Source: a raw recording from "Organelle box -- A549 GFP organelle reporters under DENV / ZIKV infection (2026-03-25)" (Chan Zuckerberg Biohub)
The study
Live A549 human lung adenocarcinoma cells, each well carrying one GFP-tagged organelle marker (NPM1, H2BC21, ACTB, SLC3A2 or G3BP1), were imaged in 3D every 6 h on a spinning-disk confocal in two uninfected wells, a Dengue-virus well and a Zika-virus well. With this marker there are 9 Zika, 9 Dengue and 18 uninfected fields.

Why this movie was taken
It is one field of the Zika well (D1), to be compared with the other conditions; nobody chose it for what it shows. Left: GFP-tagged NPM1, a nucleolus marker, as a maximum projection that may not span the full cell depth (gamma 0.7, fixed contrast; the brightest parts can saturate). Right: label-free phase of the same field, one plane, reconstructed from brightfield. Scale 0.353 µm per pixel. Only 4 frames, at 0, 6, 12 and 18 h after the first; virus was added a few hours before filming, exact delay and dose not given. No channel reports which cells are infected. Cells can move, divide or detach unseen between frames. Bleaching, drift and focus are uncorrected. Fields of one well may overlap and are not independent replicates.

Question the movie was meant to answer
In a well given Zika virus, do the NPM1-GFP pattern, the nuclei or the cells' appearance in phase change over 18 h, and if so, does this differ from uninfected wells?

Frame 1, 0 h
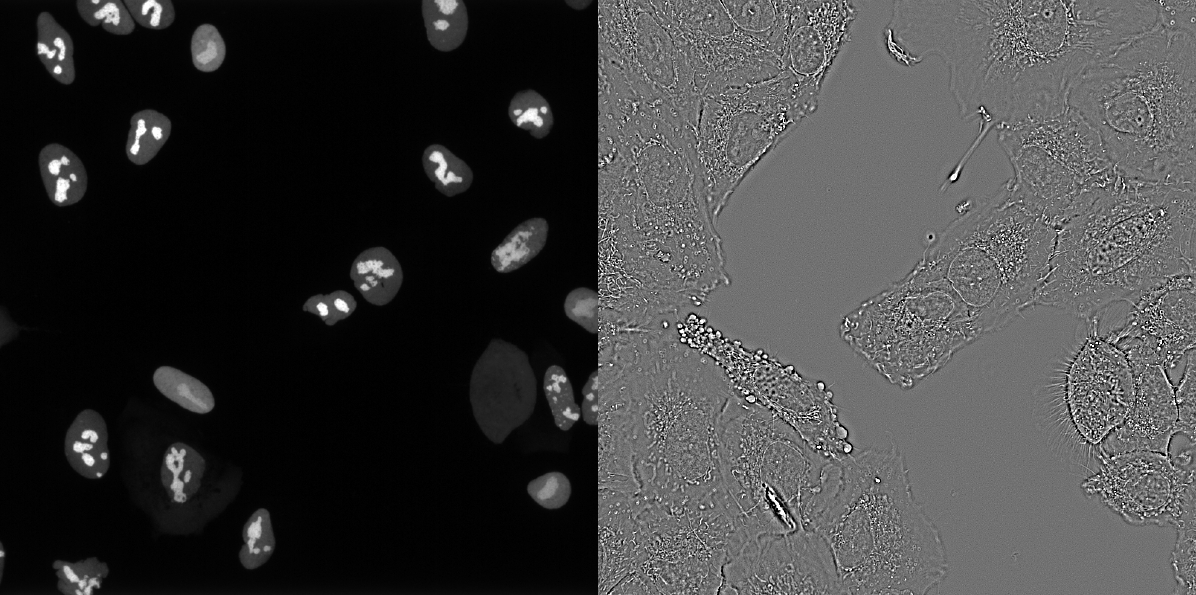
These are A549 lung cancer cells, spread as flat epithelial sheets around open substrate, each reporting its nucleoli through NPM1-GFP. NPM1 concentrates in the granular outer layer of the nucleolus, where ribosomal subunits are assembled, and exchanges with a dilute nucleoplasmic pool. From other work, its retention depends on rRNA (PMC4786410), so nucleolar stress can release it into the nucleoplasm. Zika replicates on ER membranes in the cytoplasm, but its capsid can reach the nucleolus, and in neural progenitors infection lowered nucleolar NPM1 (PMC5709411).

Most cells hold NPM1 in several bright, lobed nucleoli over dim nucleoplasm, the usual pattern of active A549 nuclei. A few smooth nuclei differ, with brighter nucleoplasm and nucleoli only 2 to 3 times brighter than it; one of these, elongated, belongs to a cell whose edges are covered in blebs. Its state is unknown, but an uninfected field at the same time holds a similar weak-contrast nucleus in a cell edged with blebs, so the combination does not need virus.

Two cells appear to be dividing. A compact cell at the sheet edge, anchored by retraction fibres, has NPM1 spread throughout its body with no nucleoli, probably in mitosis. Behind the sheet tip, a nucleus with coarse, condensed-looking chromatin texture holds ragged, patchy NPM1, probably in prophase. Faint cytoplasmic NPM1 in one spread cell may follow a recent division or reflect variable expression. With virus already present, this is not a pre-infection baseline.

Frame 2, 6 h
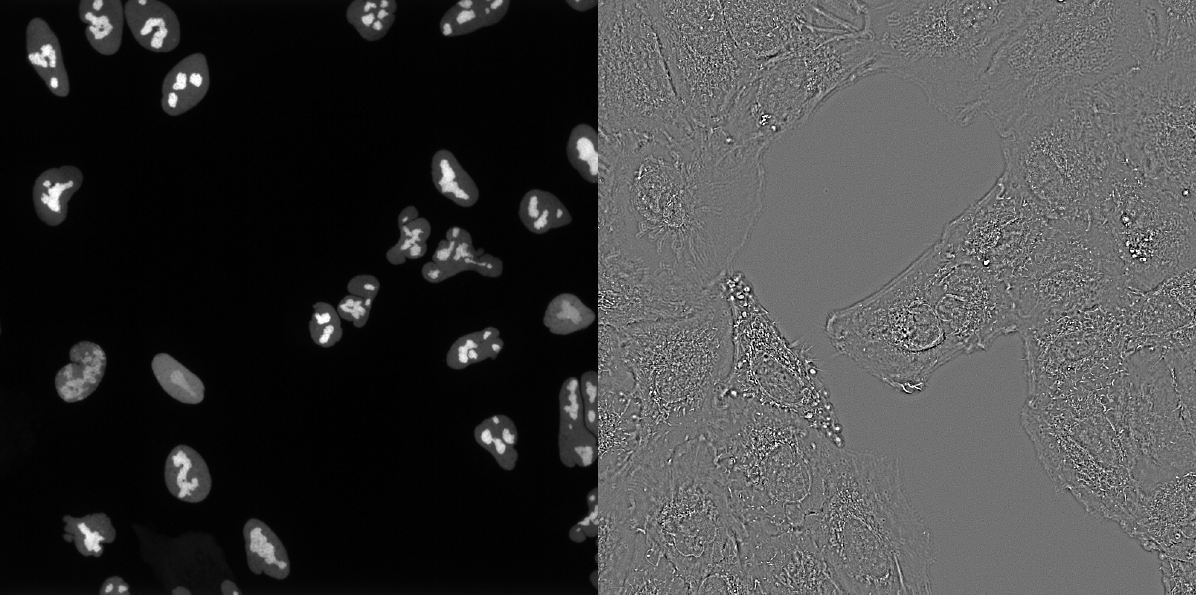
Cells have divided, and deeply lobed nuclei have appeared where they did so. Behind the sheet tip, the single prophase-like nucleus is gone and two deeply lobed nuclei lie in its place, one with nucleolar material drawn out as a thread into a side lobe; they are probably its daughters. Their lobes may therefore come from the way chromosome groups are enclosed at mitotic exit. At the tip itself, the rounder of two neighbouring nuclei also appears folded, with no added nucleus beside it, so division does not explain every case. In other work Zika gathers microtubules and vimentin into cages around its perinuclear replication sites (PMC11891074), which might indent nuclei, but uninfected fields also contain lobed nuclei at this time, so lobing cannot be taken as a sign of infection.

NPM1 still fills bright nucleoli over dim nucleoplasm, with contrast unchanged in the typical nucleus. The presumed mitotic cell is gone, and the two nuclei now flanking its former place are its likely daughters. In the sheet carrying the blebbing cell, an indented nucleus now holds patchy, ragged NPM1, so another cell may be preparing to divide. Faint cytoplasmic NPM1 has cleared from the spread cell of 0 h. The sheets have joined across the top of the gap, whose visible area has shrunk by nearly a fifth. The blebbing cell remains attached with weak nucleolar contrast; it seems to have fewer blebs, though phase detail is weaker throughout this frame.

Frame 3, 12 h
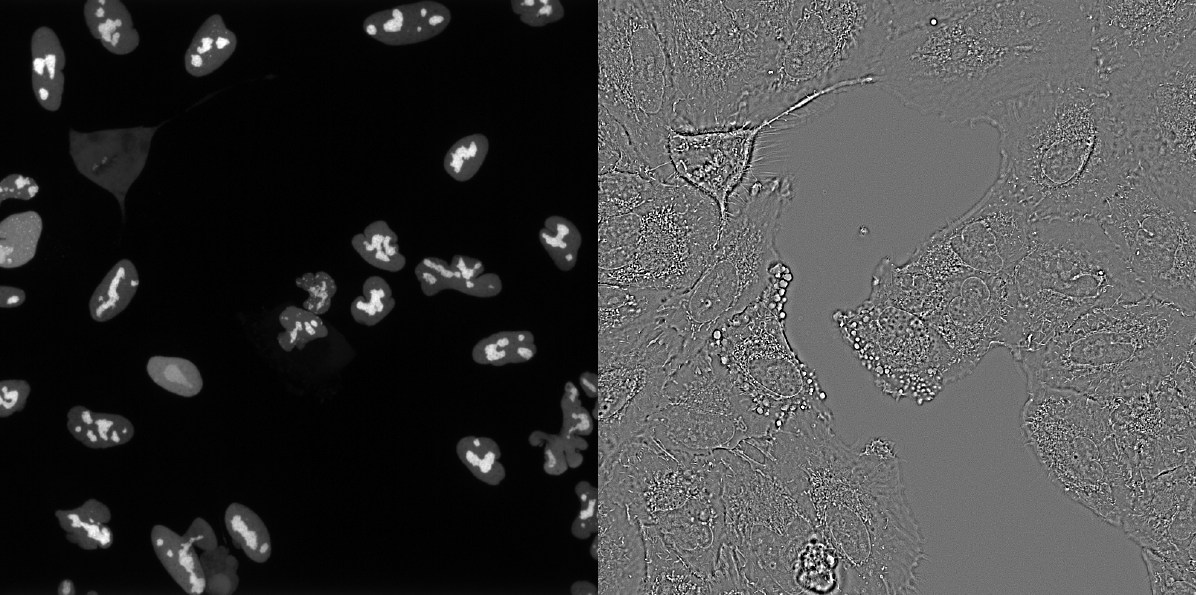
Division continues while most of the population still holds NPM1 in bright nucleoli, with contrast unchanged in the typical nucleus, so no general nucleolar release has occurred. In the sheet above the blebbing cell, a cell at the gap edge has contracted into a compact body on retraction fibres and spread NPM1 throughout it, apart from a faint central streak. It is probably in mitosis, when nucleoli disassemble and some NPM1 coats the chromosomes (PMC4032110). The patchy, indented nucleus of 6 h is gone and nuclei with compact nucleoli occupy its area, which fits a division there, although its daughters cannot be traced.

At the sheet tip, now covered in blebs, two lobed nuclei carry small NPM1 specks beside their nucleoli, and faint NPM1 fills nearby cytoplasm. They are probably recent daughters still rebuilding nucleoli: the group has gained a nucleus, and an uninfected field at 6 h shows a neighbouring pair with the same specks, cytoplasmic NPM1 and blebbing edges.

Near the field's lower border, a rounded, vesiculated cell overlies dim, clumped NPM1 without bright nucleoli, probably a dying cell. The blebbing cell keeps larger blebs, yet stays attached with weak nucleolar contrast. On the opposite side of the gap, behind the sheet margin where the 0 h mitotic cell lay, a cluster of very deeply lobed nuclei now occupies the place of smooth, elongated ones. Some nuclei behind the tip look smoother, suggesting lobing can partly reverse.

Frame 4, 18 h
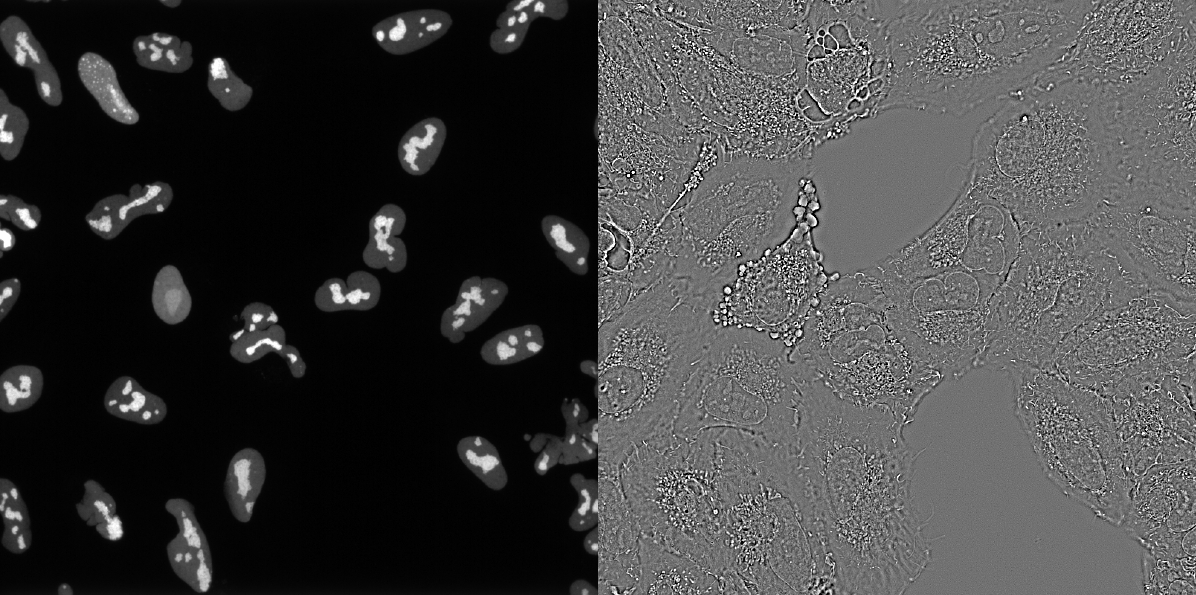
The population keeps making and holding nucleoli through 18 h: nearly all nuclei show bright NPM1 over dim nucleoplasm, and contrast in the typical nucleus has not fallen, so no general nucleolar release has developed. The sheet tip has met the opposite sheet, splitting the gap in two, with about half of its 0 h area left. In the nuclei there, the specks and cytoplasmic NPM1 have given way to compact nucleoli, which favours post-mitotic rebuilding over progressive fragmentation, although the nuclei remain lobed. The comparable uninfected pair changed in the same way within 6 h and also stayed lobed, so the lobed shape can outlast an ordinary division. Deep lobing also persists in the cluster on the other side of the gap.

The compact, presumed mitotic cell is gone and spread cells occupy its area, which fits completed division, but no daughters can be identified. The presumed dying cell's clumped NPM1 has also disappeared; a dense granular body at the field border nearby leaves open whether it detached or moved out.

The blebbing cell has contracted, yet its smooth nucleus still has weak nucleolar contrast, so this is a lasting state. In the sheet above it, another weak-contrast nucleus carries many fine NPM1 specks, of unknown cause. At the top, a cell is ringed by clear blisters, vacuoles or gaps left as it shrank, beside a small nucleus with NPM1 massed at one end, probably stress or early death. In other work Zika causes ER-derived vacuolation (PMC6971992). Another field of this Zika well contains several such cells at 18 h and three uninfected fields contain none, so this is the change most worth testing, although no marker shows infection.

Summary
NPM1 condenses with rRNA and assembling ribosomal subunits in nucleoli and exchanges with a dilute nucleoplasmic pool, so its contrast reflects nucleolar organisation but does not measure ribosome output. At 0 h, most of these A549 cells held bright, lobed nucleoli, while a few smooth nuclei had weak nucleolar contrast. Most cells kept the bright pattern through 18 h, with the typical nucleolus staying about 7 times brighter than its nucleoplasm. Cells kept dividing: compact cells with dispersed NPM1 at 0 h and 12 h were probably mitotic, each gone by the next frame, and a prophase-like nucleus at 0 h was replaced by two deeply lobed nuclei at 6 h.

Specks and faint cytoplasmic NPM1 at the sheet tip at 12 h gave way to compact nucleoli in still-lobed nuclei by 18 h, as expected of recent daughters. A second lobed cluster appeared across the gap at 12 h. The sheets joined above the gap by 6 h and across it by 18 h, about halving the open area. One probable dying cell appeared at 12 h and was out of view at 18 h, when another cell had become ringed by blisters.

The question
Partly for change within this field; only tentatively for the difference from uninfected wells. No general NPM1 release is seen, and weak-contrast nuclei do not accumulate (four at 0 h, two at 18 h, counting those at the border). Lobed nuclei are more evident at 6, 12 and 18 h than at 0 h, but three uninfected fields from two wells also contain them, including after division, and they also contain weak-contrast nuclei and blebbing cells, so none of these distinguishes this field. In phase the sheets spread. The one candidate difference is the blistered cell at 18 h: another Zika field has several, a third has no clear case, and none stands out in the three uninfected fields. No frame identifies infected cells, the 0 h frame follows virus addition, and the 9 Zika fields come from one well, so this remains a lead.

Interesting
1. One cell blebs at the gap edge in every frame while its smooth nucleus keeps nucleoli only about twice as bright as the nucleoplasm. This could be a lasting state of reduced ribosome production with high cortical contractility, perhaps in a non-dividing cell, rather than rapid death. Blebbing cells with weak-contrast nuclei in uninfected fields argue against a need for virus; the persistence is fairly certain, the cause unknown. Label new RNA with EU, stain fibrillarin and a proliferation marker, and inhibit ROCK.

2. Deeply lobed nuclei appear where cells seem to have divided, and their nucleoli recondense while the lobes remain. Incomplete gathering of chromosomes at mitotic exit is the likeliest source, since uninfected daughters do the same; cytoskeletal force or a weak lamina could add to it, and one tip nucleus folded without visible division. Confidence is moderate at 6 h spacing. Film chromatin and lamin every few minutes through mitosis in infected and uninfected wells.

3. At 18 h, a blistered cell has a small nucleus with NPM1 massed at one end. This could be nucleolar collapse during stress, vacuolating death or simple shrinkage from neighbours. Similar blistering in another Zika field makes a virus effect plausible, but confidence is low without an infection marker. Count such cells in every field, image with ER and membrane-integrity markers, then stain for viral E protein.

